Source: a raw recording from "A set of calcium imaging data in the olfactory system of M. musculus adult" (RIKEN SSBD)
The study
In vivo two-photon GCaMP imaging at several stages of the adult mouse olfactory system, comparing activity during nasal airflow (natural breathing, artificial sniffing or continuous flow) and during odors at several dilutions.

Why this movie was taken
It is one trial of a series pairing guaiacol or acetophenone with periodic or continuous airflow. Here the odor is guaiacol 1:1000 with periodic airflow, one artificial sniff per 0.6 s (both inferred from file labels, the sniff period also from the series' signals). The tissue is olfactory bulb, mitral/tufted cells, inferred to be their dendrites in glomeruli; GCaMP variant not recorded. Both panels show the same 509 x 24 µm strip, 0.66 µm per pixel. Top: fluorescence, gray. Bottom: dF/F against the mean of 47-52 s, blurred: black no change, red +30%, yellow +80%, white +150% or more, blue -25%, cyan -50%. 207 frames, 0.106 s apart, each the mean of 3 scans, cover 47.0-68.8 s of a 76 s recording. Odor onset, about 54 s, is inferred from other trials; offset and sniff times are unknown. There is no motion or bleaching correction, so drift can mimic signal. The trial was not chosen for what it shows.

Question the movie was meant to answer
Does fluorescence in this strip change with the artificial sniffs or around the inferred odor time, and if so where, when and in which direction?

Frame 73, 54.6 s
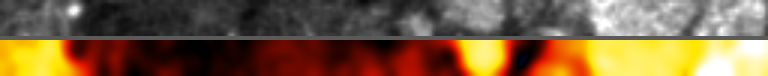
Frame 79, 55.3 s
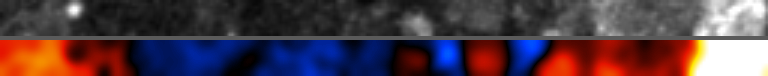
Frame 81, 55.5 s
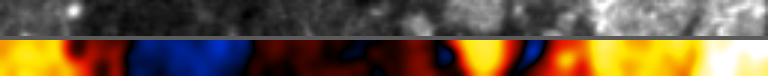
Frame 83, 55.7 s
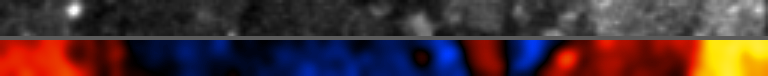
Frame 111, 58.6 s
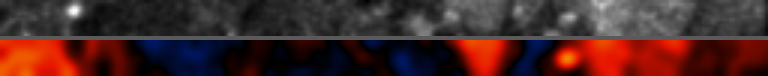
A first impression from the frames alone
One burst to the first odor sniff, then a lasting loss of the airflow rhythm. Frames: the central neuropil cycles strongly with the sniffs before odor, rises to about 30-40% once at 54.7 s, then gives no comparable burst on the next nine odor sniffs while its neighbours do. Its sniff swing shrinks to about a third by 58 s and about a fifth by 68 s, roughly 8 s after the odor response ends, although neighbouring regions swing fully again. Inference: one short excitation, or surround inhibition begun by it, may switch this glomerulus out of airflow following for many cycles, acting as an odor-onset detector with a long memory. Plain adaptation of its own receptor fits less well, because the rhythm precedes odor and stays lost after it. Masking of the airflow drive by lingering odor is possible.

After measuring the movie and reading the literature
Glomerulus loses its sniff rhythm after guaiacol
In both guaiacol trials with pulsed air, one patch of the mouse smell centre that had pulsed with every puff of clean air fired once when the odor arrived, pulsed weakly during it, and afterwards sat at a raised, slowly fading level with little pulsing for at least 8 seconds, while tissue next to it kept its rhythm.

What could not be tested comes first: sensory input was not imaged, there is no odor-free trial or dose series, recovery was not filmed, and all trials show one field. The cause is therefore open.

What is seen is solid. Before guaiacol a patch about 90 um wide, presumably one glomerulus, pulses steadily with every artificial sniff (31, 30, 31 units). It bursts to 221 on the first odor sniff, then peaks at only 116-142 on the next nine, while a neighbour fires strongly on all ten. After the odor its swing is 0.38, then 0.27 of baseline; in the second guaiacol trial 0.32, then 0.19. By then its fast variation is close to that of a trial with no sniff rhythm. A scan of all 48 columns, with no region chosen, finds late rhythm loss under a raised mean in the same nine adjoining columns in both guaiacol trials and in none in both acetophenone trials.

The first reader missed the offset. Fluorescence jumps (peak 198) and stays up, with troughs at 155 above the old peaks at 147, then decays over 5-7.5 s in 3 of 3 guaiacol trials, including one with continuous air. A lasting inhibitory switch does not describe that. I read it as excitation, then suppression, then an off or rebound excitation during which the patch follows airflow poorly.

Acetophenone gives the control: the same patch's rhythm afterwards is about three times baseline, so the indicator is not at its ceiling and the effect is odor specific. It also gives a caution: after acetophenone 20-23 of 47 columns lose over half their rhythm, mostly with depressed signal. Rhythm loss alone is ordinary; rhythm loss under a raised signal is the unusual part. Region L shows a weaker version. Movement, clipping, 3-scan averaging, row averaging and the excerpt do not produce it, and the first burst may contain some valve transient.

Nose or bulb is undecided. Published imaging ties M/T suppression to reduced input, favouring the nose; but in continuous air region R shows no lingering response while the plateau is present, which weakens simple odor residue. Nearest opened paper: PMC8059884, with onset transients, biphasic responses and slow returns; left as new is the airflow rhythm lost under a raised after-level. The probable source, Iwata et al. 2017, could not be read. Next: sensory-terminal or glutamate imaging of the same glomerulus, across guaiacol doses, in longer recordings with odor-free trials.

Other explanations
1. Persistent surround inhibition begun by the first burst (first reader's favourite): fits the early odor phase (peaks 147 to 124, troughs about unchanged, 86 to 91). Against it afterwards: mean is 1.19-1.39 times baseline, not lower. As cause of the post-odor loss about 10%; during odor about 40%.
2. Rebound or disinhibition within the bulb at odor offset: fits the abrupt jump (119-135 to 198) and the plateau in both airflow modes. About 35%; sensory-terminal imaging would separate it from a sensory origin.
3. Indicator ceiling: the same region swings with amplitude 88 around mean 197 in trial 100, and in 104 amplitude falls as the mean comes down. About 3%.
4. Drift, focus or bleaching: no shift, C pattern correlation at least 0.96, adjacent columns keep their rhythm (0.90, 0.98), repeats in 103. A small purely axial shift is not directly measured. About 2%.
5. Averaging, excerpting or projection: 3-scan averaging gives about 5.7 samples per sniff throughout and cannot flatten one patch only; the drop survives alternate-frame halves (0.23-0.31 in 104, 0.15-0.22 in 103) and three separate row bands (0.16-0.33). Spatial averaging of out-of-step pixels: pixelwise amplitude also falls, 30.5 to 9.1. The excerpt (47-68.8 of 76 s) hides recovery. About 2%.
6. Natural loss of rhythm with time: baseline is flat for 7 s and rhythm grows in 99 and 100, but no odor-free trial exists. About 3%.
7. First burst is partly a valve pressure transient: region B's first pulse is also its largest, and G2 shows a small bump around onset. About 25% for part of the burst; does not explain the after-state.
8. Generic post-odor loss: after acetophenone, 20-23 of 47 rhythmic columns fall below half, mostly with depressed mean (19-21 below 0.9) and none with mean above 1.1. Rhythm loss as such is therefore common; loss with a RAISED mean is what is unusual.

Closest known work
Nearest opened: PMC8059884 (passages). Glutamate input to mouse M/T dendrites shows onset transients, prolonged increases returning slowly after odor offset, biphasic responses (3.5% of pairs), and suppression matched in M/T calcium. Same: onset transient, biphasic shape, slow return. Left as new: following a pre-odor clean-air rhythm through the odor and finding it lost under a raised after-level, in the passages read.
PMC4735300 (opened; fly sensory neurons): some odorants leave prolonged tonic receptor activity that blocks later responses to another odorant. Same logic; differs: fly, odor not airflow, no suppression phase.
PMC3578271 (opened): mouse juxtaglomerular neurons with OFF and inhibited responses. Same: OFF excitation exists; differs: cell bodies, no rhythm measured.
PMC7378796 (opened): sniff-locking in sensory, mitral and tufted cells; no loss of locking after odor in the passages read.
PMC7335155 (opened): antagonism in mouse sensory neurons; possible mechanism, mixtures not airflow.
PMC8474650 (listed in a check, not opened): bulbar adaptation to odor.

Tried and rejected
Drift and pattern change (none in C); desynchronised pixels; frequency change (post-odor best fit in C 1.64-1.66 Hz, near 1.67); clipping and duplicated frames (none); off-frequency noise floor; region-choice bias (blind scan of 48 columns returns the same patch in both trials); aliasing and row averaging (drop survives); time-on-air.
Went against the reading: rhythm loss after odor is common after acetophenone; region L shows a weaker similar change; R's lingering pulse is absent in continuous air although C's plateau is present; the decline of C's rhythm is not monotonic.
Recovery time cannot be measured because the movies end at 68.8 s; both guaiacol periodic trials start with full rhythm, so if trial numbers follow recording order the effect clears between trials.

